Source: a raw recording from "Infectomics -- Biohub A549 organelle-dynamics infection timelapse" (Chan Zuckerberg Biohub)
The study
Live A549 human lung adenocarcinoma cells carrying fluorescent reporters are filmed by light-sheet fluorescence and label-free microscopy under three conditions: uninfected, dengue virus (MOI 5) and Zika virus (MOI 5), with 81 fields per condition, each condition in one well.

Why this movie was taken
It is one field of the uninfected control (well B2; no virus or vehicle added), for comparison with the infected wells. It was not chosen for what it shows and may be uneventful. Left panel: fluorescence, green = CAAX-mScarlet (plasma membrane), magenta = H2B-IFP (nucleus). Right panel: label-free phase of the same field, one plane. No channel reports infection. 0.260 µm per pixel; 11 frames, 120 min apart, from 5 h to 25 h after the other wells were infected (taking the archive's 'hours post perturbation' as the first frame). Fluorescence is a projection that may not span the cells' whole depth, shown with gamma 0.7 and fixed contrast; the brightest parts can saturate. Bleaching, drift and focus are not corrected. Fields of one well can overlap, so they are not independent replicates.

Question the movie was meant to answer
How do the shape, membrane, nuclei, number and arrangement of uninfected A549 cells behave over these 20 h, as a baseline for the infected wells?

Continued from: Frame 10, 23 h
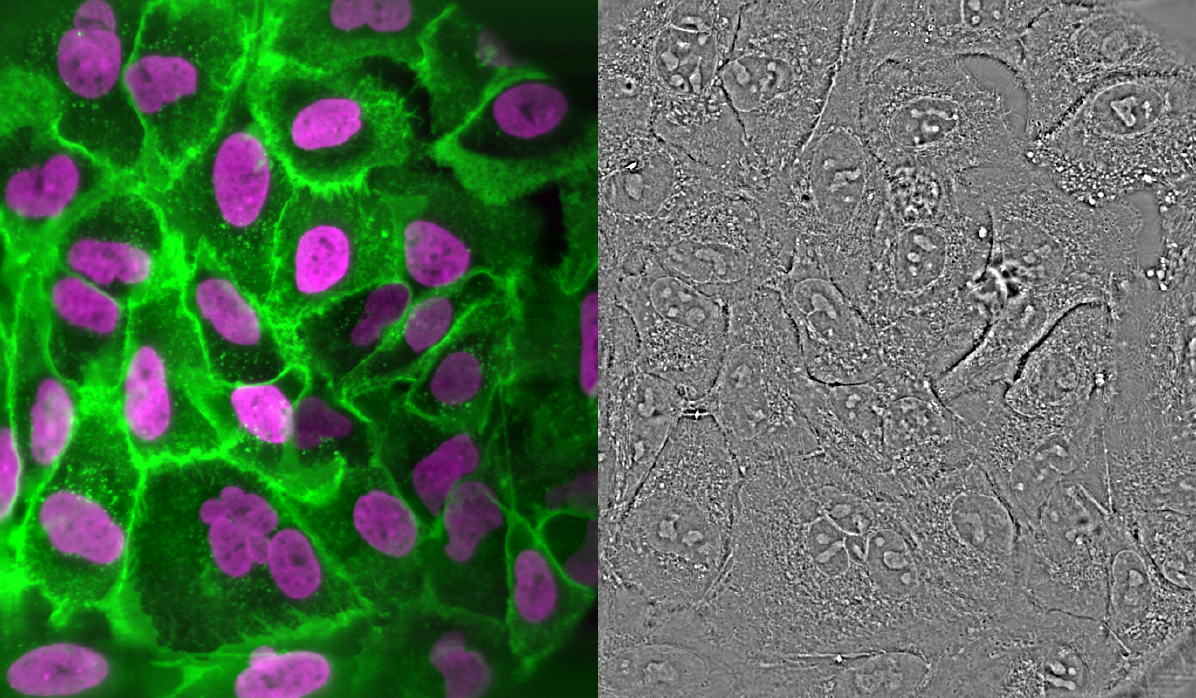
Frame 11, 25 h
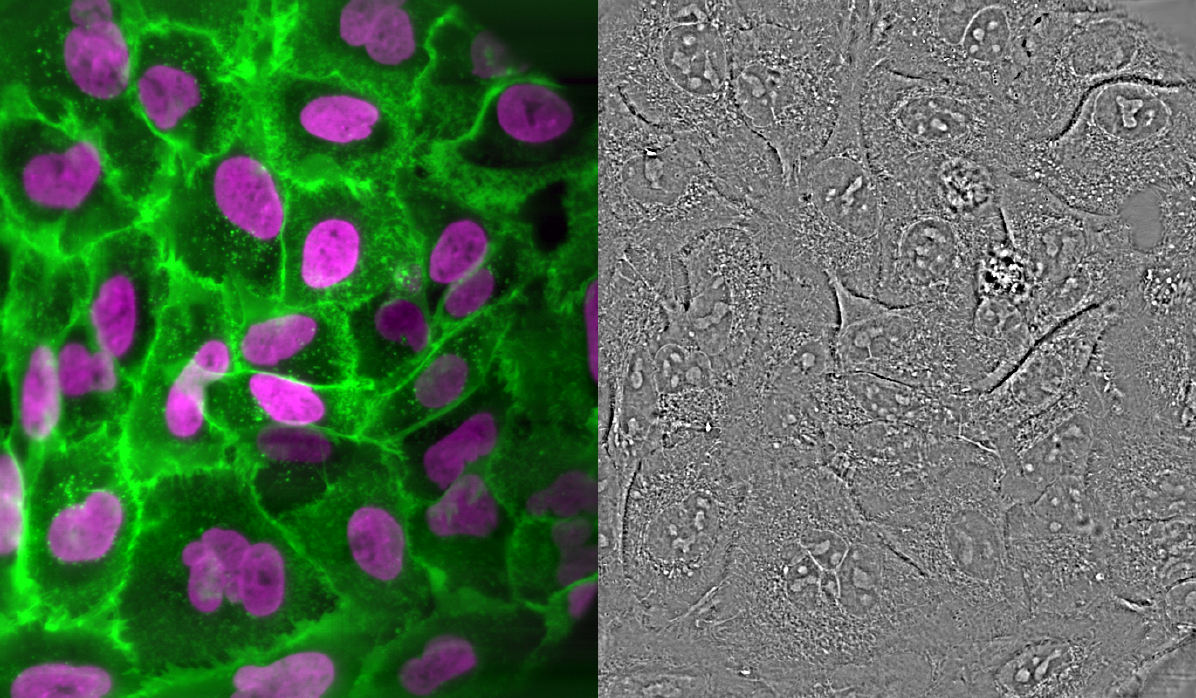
The growing culture has nearly closed into a continuous sheet, and its cells now deform one another rather than spread into space. The upper gap is filled, leaving only small bare patches. The left daughters from 21 h have moved apart again, their nuclei from about 26 to 40 µm, while two neighbouring cells wedge between them. The taut strand has given way to a short line ending in a phase-bright granule, perhaps a midbody remnant, which would fit abscission without proving it. The right daughter's smooth oval nucleus is now bent and narrowed beneath a CAAX-rich band, probably a neighbour's overlapping edge compressing it, though a projection cannot show that contact.

The low-CAAX daughters have separated to about 42 µm, and the angular nucleus beside one is oval again, consistent with transient squeezing. The multilobed nucleus draws its oval end lobe back against the others, with no CAAX border between them and still without visible harm.

No new mitosis or death is evident. The corpse debris persists as a granular clump with H2B and CAAX specks. Uninfected cells thus include division, migration, occasional death, and both reversible and persistent nuclear irregularity, so irregular nuclei alone would not indicate infection.

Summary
A549 cells pull themselves over the substrate with actin-driven ruffles and adhesions, release it to divide, then respread until neighbours confine them. From 5 to 11 h the culture was subconfluent: a rounded pair respread by 7 h, and spindle-shaped cells migrated into the gap. One cell blebbed and lost nearly all its H2B at 11 h, probably by apoptosis. Division recurred: the best-supported one showed two condensed chromatin masses 17 µm apart at 13 h and respread daughters 34 µm apart at 15 h. Condensed chromatin appeared again at 17 and 21 h, each time followed by paired interphase nuclei. The migrating spindle cell left its tail tip behind at 17 h. By 25 h the cells formed a nearly continuous sheet with CAAX-rich borders, and nuclei in the field had risen from about 20 to just over 30, counting those cut by the edges. Division probably contributed most, but cells also crossed the field's edges.

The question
The movie answers this partly. Uninfected cells change from polarised, ruffled migrants with open margins (5–11 h) to crowded cells with continuous borders (21–25 h). Nuclei are mostly oval, but indentation, lobing and compression occur throughout, some of it reversing between frames. Two other fields of this well also contain abnormal nuclei: a fine H2B bridge joining two nuclei, and a cluster of three. Division (13–15, 17–19 and 21–23 h) outpaces visible death (11 h), so density rises. Irregular nuclei, rounding, blebbing and debris therefore cannot alone indicate infection. The movie gives no reliable rates: two-hour gaps miss most mitoses and break cell identities, the projection may miss chromatin in rounded cells, and this is one field from one well. Comparison with infection needs the other wells.

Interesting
1. A cell with a multilobed nucleus stayed spread for 20 h without visible division or death. One oval lobe stood partly apart from the others from about 19 h, with no CAAX border between them. It could be a polyploid, arrested cell after failed segregation; elsewhere, many-nucleated giant A549 cells that had almost stopped dividing were abundant after staurosporine but not in untreated cultures [PMC6199859]. I am confident it persisted, less so of the cause. Lamin staining, DNA content, p21 and longer tracking would test this.

2. Chromatin condensed while cells were still elongated (17 and 21 h). The 17 h cell gave two lumpy nuclei with a CAAX line between them, so cytokinesis probably succeeded. Cells physically prevented from rounding suffer spindle and segregation defects [PMC7423972], so incomplete rounding might have impaired segregation here; this is speculative, because rounding may simply have followed and the mother nucleus was already indented. Imaging every few minutes with a spindle marker, plus confinement or altered adhesion, would test it.

3. Corpse debris probably stayed on the sheet from 11 to 25 h, moving between cells and keeping specks of H2B. A second body, first a vesicle cluster at 5 h, probably also lasted to 25 h as a granular clump. Both suggest slow clearance; epithelial and other non-professional phagocytes can take hours to respond to a corpse [PMC5712531]. Confidence is moderate, as identity was inferred between frames. A pH-sensitive corpse label and three-dimensional imaging would separate attachment from engulfment.

